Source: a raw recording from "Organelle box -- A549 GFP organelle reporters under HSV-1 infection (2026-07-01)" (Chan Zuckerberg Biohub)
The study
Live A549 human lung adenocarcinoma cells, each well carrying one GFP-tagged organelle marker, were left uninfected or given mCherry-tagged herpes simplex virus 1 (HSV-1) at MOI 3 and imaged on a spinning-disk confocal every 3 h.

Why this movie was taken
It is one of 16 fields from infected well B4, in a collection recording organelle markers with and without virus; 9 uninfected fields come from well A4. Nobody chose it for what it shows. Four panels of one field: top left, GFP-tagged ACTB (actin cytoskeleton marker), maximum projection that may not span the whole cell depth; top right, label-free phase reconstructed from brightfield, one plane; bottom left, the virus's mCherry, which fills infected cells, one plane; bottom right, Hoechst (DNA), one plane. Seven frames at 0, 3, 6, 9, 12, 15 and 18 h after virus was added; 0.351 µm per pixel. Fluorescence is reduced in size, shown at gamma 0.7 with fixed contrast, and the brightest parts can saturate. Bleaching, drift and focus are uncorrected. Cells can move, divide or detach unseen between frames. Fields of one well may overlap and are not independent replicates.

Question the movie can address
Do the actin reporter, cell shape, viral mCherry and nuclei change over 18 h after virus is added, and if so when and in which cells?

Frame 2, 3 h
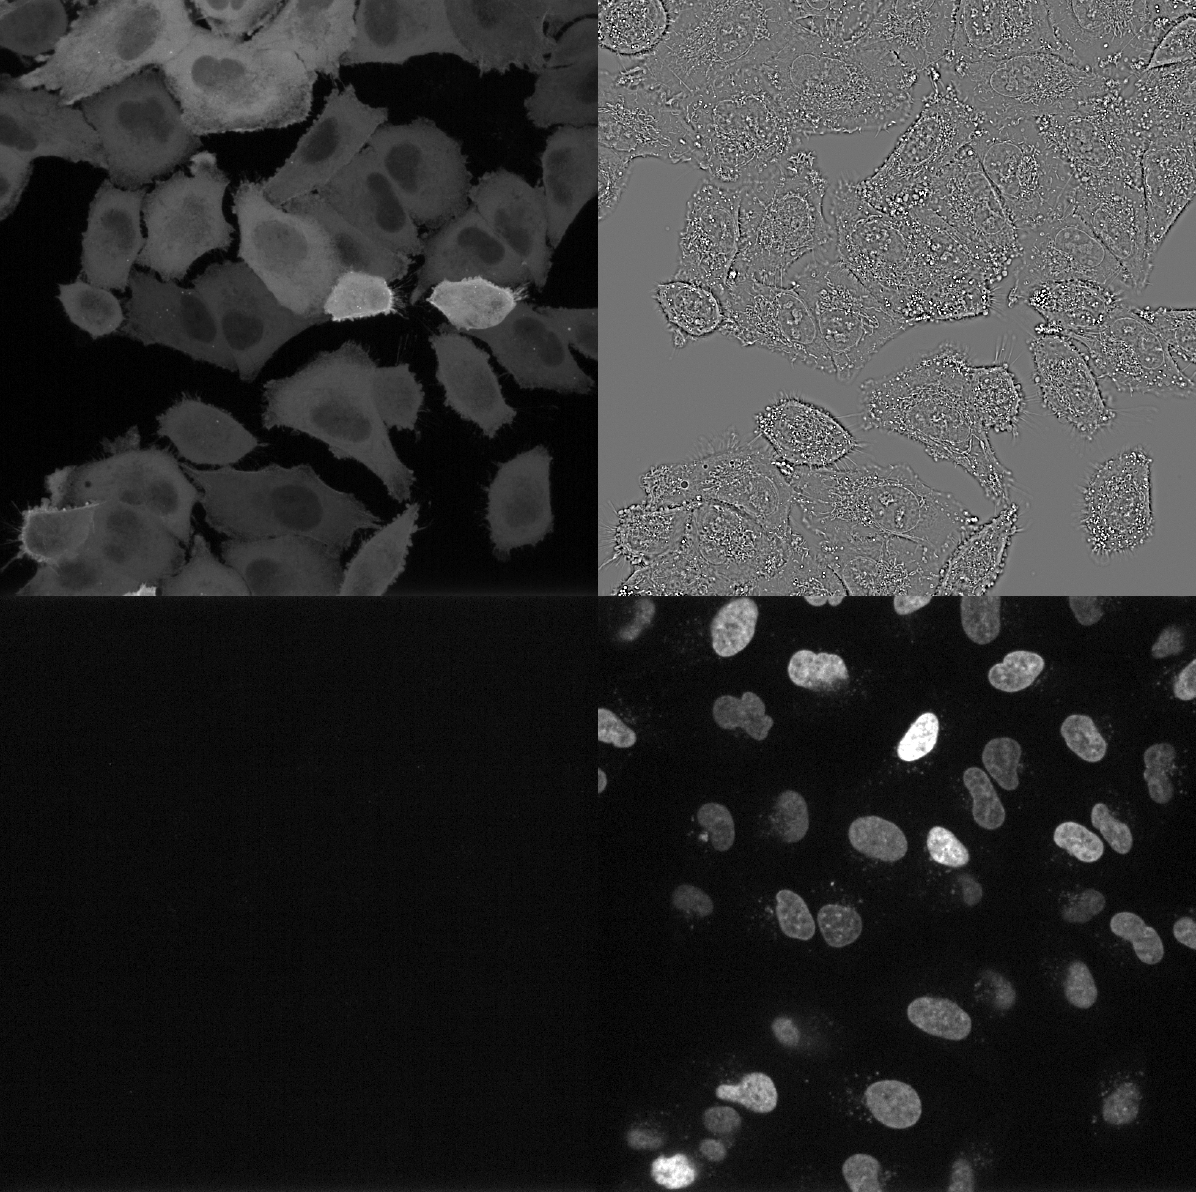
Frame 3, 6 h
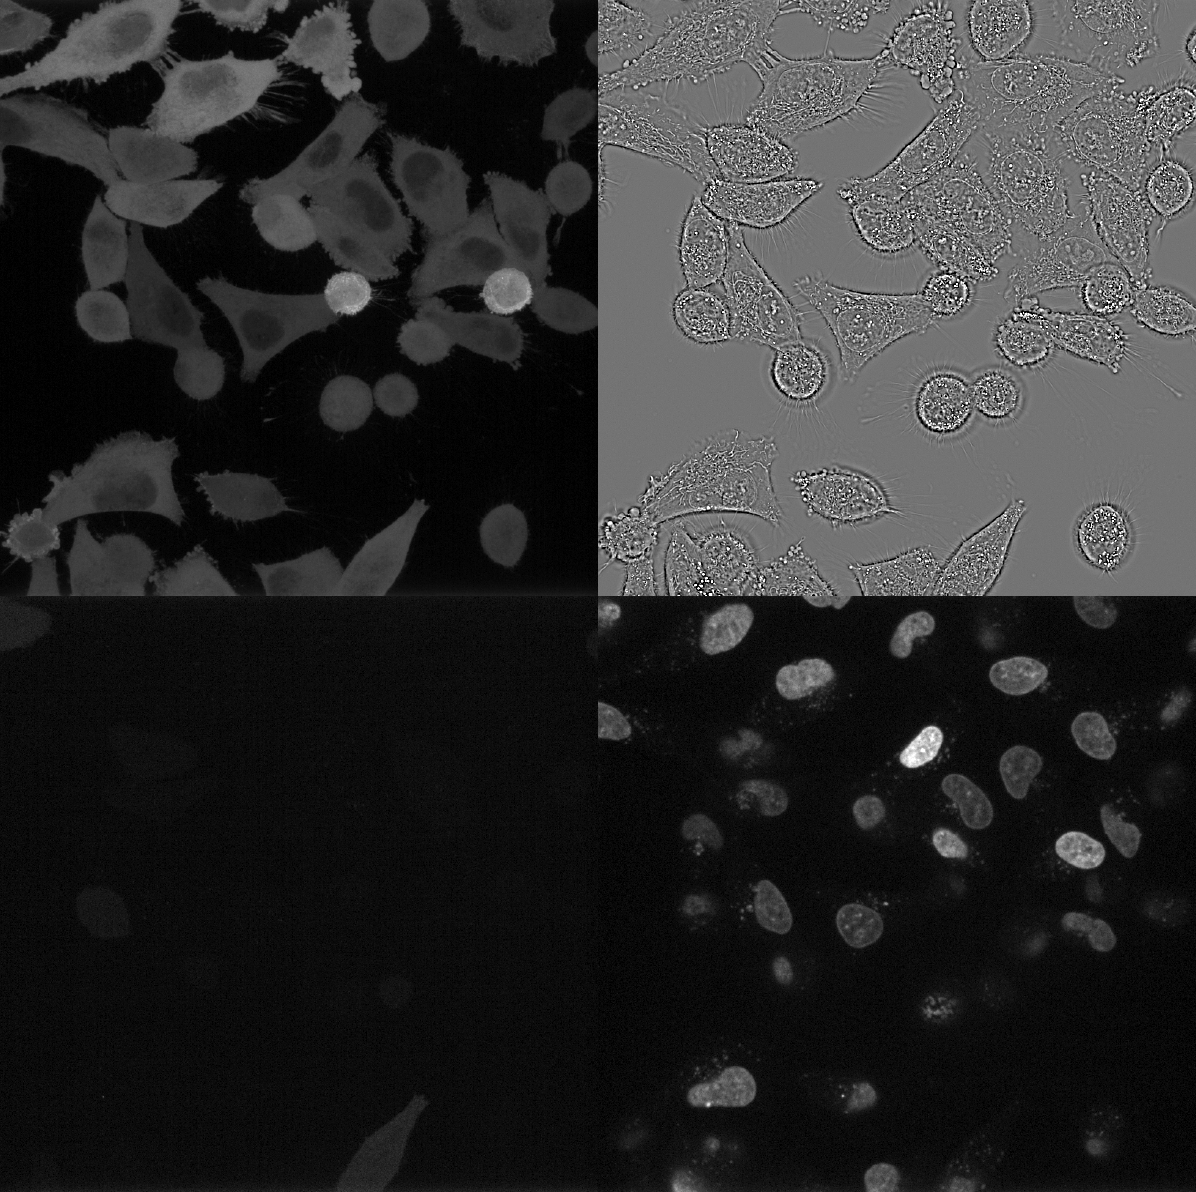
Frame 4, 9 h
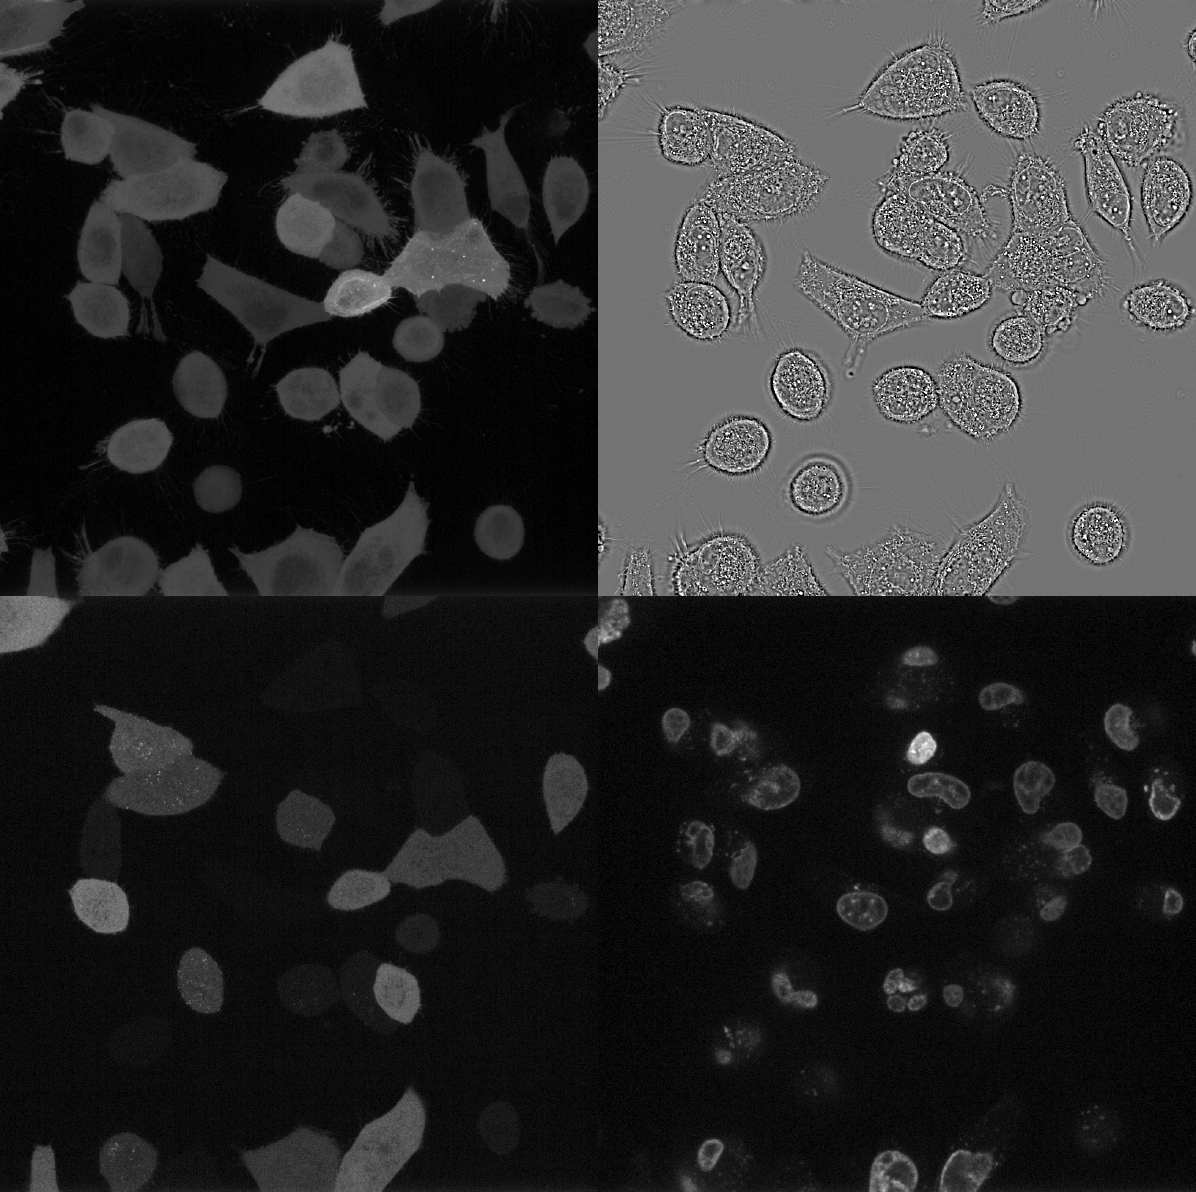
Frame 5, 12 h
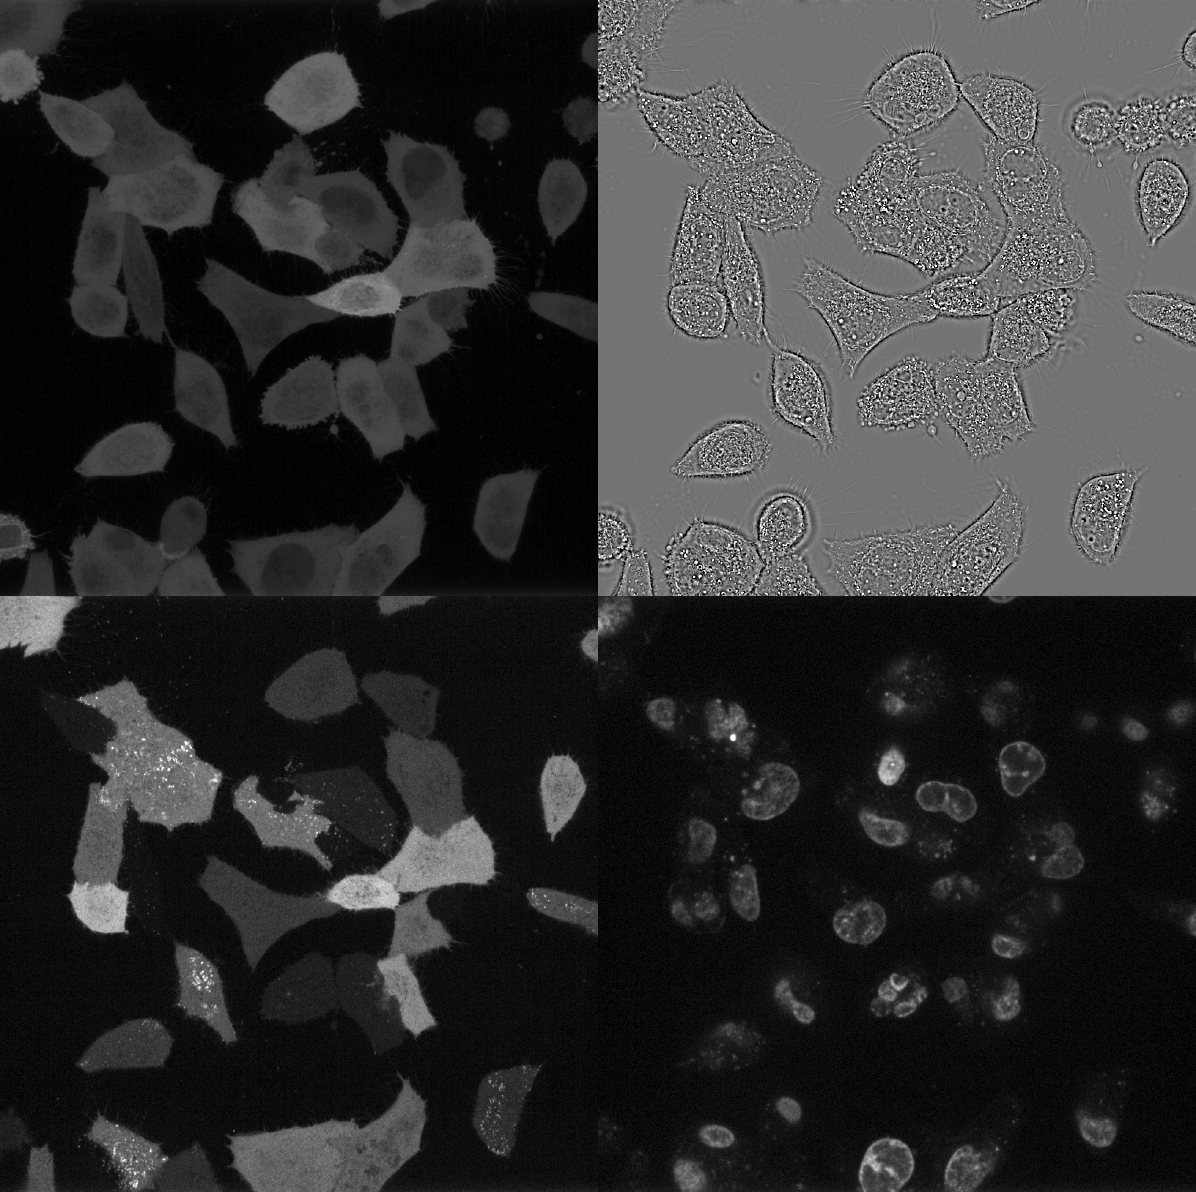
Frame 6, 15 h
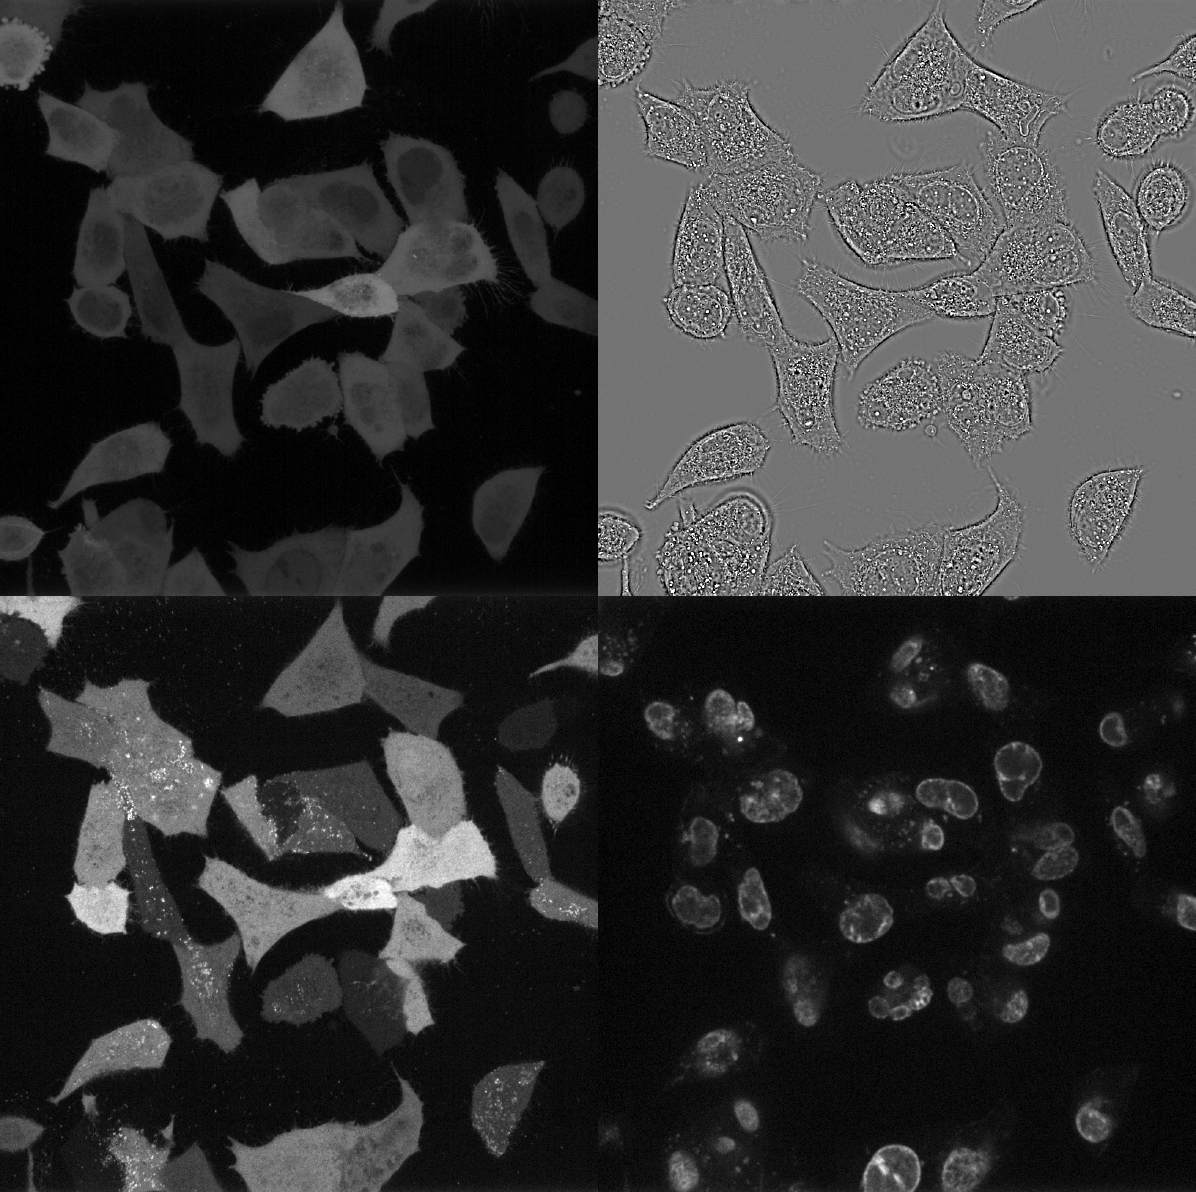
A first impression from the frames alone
Retraction and rounding precede detectable viral mCherry and partly reverse while mCherry rises. Seen: cells retract by 3 h with mCherry at background. Cover is lowest at 9 h, then many cells flatten and rejoin from 12 to 18 h as mCherry climbs. Classical HSV-1 rounding is expected to progress with infection, so a reversible contraction out of step with the reporter is unusual. Inference: it could be a response to entry or immediate-early genes later countered by viral or host re-adhesion, or a response to the inoculum that wears off. One well per condition cannot separate these.

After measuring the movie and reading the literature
Infected cells shrink early; some spread again
In one well given herpes simplex virus, lung cells pulled in and many rounded up before their red virus marker could be seen, and 16 of 37 cells that were round at 9 hours had flattened again by 18 hours while the marker rose.

The needed controls (mock or UV-inactivated inoculum, replicate wells) are missing, and the recovery is weaker than the first reader implied. Of 37 cells that looked round at 9 h in four infected fields, 16 had flattened by 18 h, 18 had not, 2 flattened and rounded again and 1 was unclear. The main field gave 9 of 12; the others 7 of 25. This count was by eye and unblinded. Automatic linking gave 7 pairs from 9 to 12 h, 3 of them growing by more than 20 %, all in the main field.

The contraction itself is firm. Cover in the main field falls from 76 % to 68, 46 and 33 % at 3, 6 and 9 h, then reaches 41 %, at every threshold tried and in label-free phase, so bleaching and projection do not explain it. Three more infected fields contract; three uninfected fields only spread. At 6 h about 70 % of the loss has happened but 8 % of cell area shows mCherry, and by 18 h nearly all does. Because mCherry is one plane with its own delay, this means before detectable reporter, not before viral genes act. Some large flat cells never contract.

Flattening in infected cells is real in individual cases. A B_4_14 cell is a 215 um2 disc at 6 h with background mCherry and covers 630 um2 at 12 h with twelvefold mCherry, though it is 436 um2 at 18 h; a main-field cell goes 700, 307, 284, then about 500 um2. Two bright B_4_13 cells stay compact. Field-level recovery is clear in two of four fields, marginal in one and not sustained in one.

What is seen is contraction in one infected well and flattening of a subset of cells while mCherry rises. Cause and mechanism are untested. Viral causation is the best reading of the contraction, since it deepens for 9 h and the cells prove infected, but the record does not mention mock inoculum for the uninfected well, so an inoculum effect that wears off, entry signalling, and ordinary HSV rounding with fluctuating shapes all survive. All infected fields share one well.

The nearest known result that I opened is vaccinia, which contracts HeLa cells within hours through F11 and RhoC-ROCK, after which they respread. What would be new is a slower, partial version for HSV-1. F-actin changes in HSV-1-infected N2A cells and pUL7-pUL51 at focal adhesions are possible mechanisms. Searches matched only titles and abstracts of open papers, so older HSV descriptions may exist. Live virus, UV-inactivated virus and virus-depleted inoculum in replicate wells every 5-10 min, with blinded tracking, would decide.

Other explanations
1. Inoculum or medium effect that wears off, 20-25 %. For: most cell area shrinks before mCherry; partial recovery. Against: contraction deepens to 9 h. Not excluded; the record does not mention mock inoculum for well A4.
2. Binding or entry signalling without viral gene expression, 10-15 %. For: onset by 3 h. Against: most contraction comes at 3-9 h.
3. Ordinary progressive HSV rounding with mixed, fluctuating cell shapes; 'recovery' is cells moving, varying and the main field being favourable, about 30 %. For: 18/37 round cells do not flatten, 2 relapse, only 7/25 flatten outside the main field, 3 of 7 automatic links. Against: large, tracked area gains in B_4_14 and B_4_7, and phase agrees.
4. Imaging artefact, under 5 %. Five thresholds, scaled threshold, phase and GFP agree.
5. Cell fusion, about 5 %: isolated single cells also flatten.
Figures overlap and do not sum to 100.

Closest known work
Nearest: PMC5425256 (passages read): vaccinia contracts HeLa and U-2 OS cells, maximum about 3 h 40 min, then infected cells respread; needs F11 and RhoC-ROCK. Same: early contraction then respreading. Differs: poxvirus, faster, mechanism shown. Left as new: a slower, incomplete version in HSV-1-infected A549 cells, in a subset of rounded cells.
PMC6249643 (passages read): vaccinia shrinkage and recovery; HSV-1-GFP in HeLa (MOI 10) cytopathic effect from 8-10 h and no volume oscillations. Same: live HSV-1 shape. Differs: no HSV respreading in the passages read; volume, not area.
PMC13431605 (passages read): HSV-1 in N2A, F-actin +47 % at 6 h, -46 % at 12 h by flow cytometry. Same: a switch at similar times. Differs: actin content, not spreading.
PMC5215335 (passages read): pUL7-pUL51 stabilises focal adhesions; mutants round faster. Candidate mechanism; no reversal shown.
PMC10385634 (passages read): Rap1b activation from 6 h in HSV-1-infected corneal cells; no such cycle.

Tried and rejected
Bleaching, threshold and gamma: rejected. Projection: GFP is a maximum projection, which shows a cell's outline and would not fake a smaller footprint that label-free phase also shows; very thin edges could be missed, but the lowest threshold (16) gives the same course. Single-plane mCherry can under-read cells out of the plane, so 8 % positive at 6 h may be an underestimate, and it is a limit on 'before mCherry'. Three-hour sampling may miss or mislink events. Cell loss: nuclei 39 to 36. Blob counts over-split nuclei, unused. Hole-filled cover for B_4_14 at 15 h (65 %) is a filling artefact; a check gives 48.7 %. Automatic round-cell counts too few because cells touch. Nuclear rim ratio noisy. Areas of tracks C, D, E, F not used where they merge with neighbours. My earlier wording 'nearly all cells' contract was withdrawn: some large flat cells stay spread.

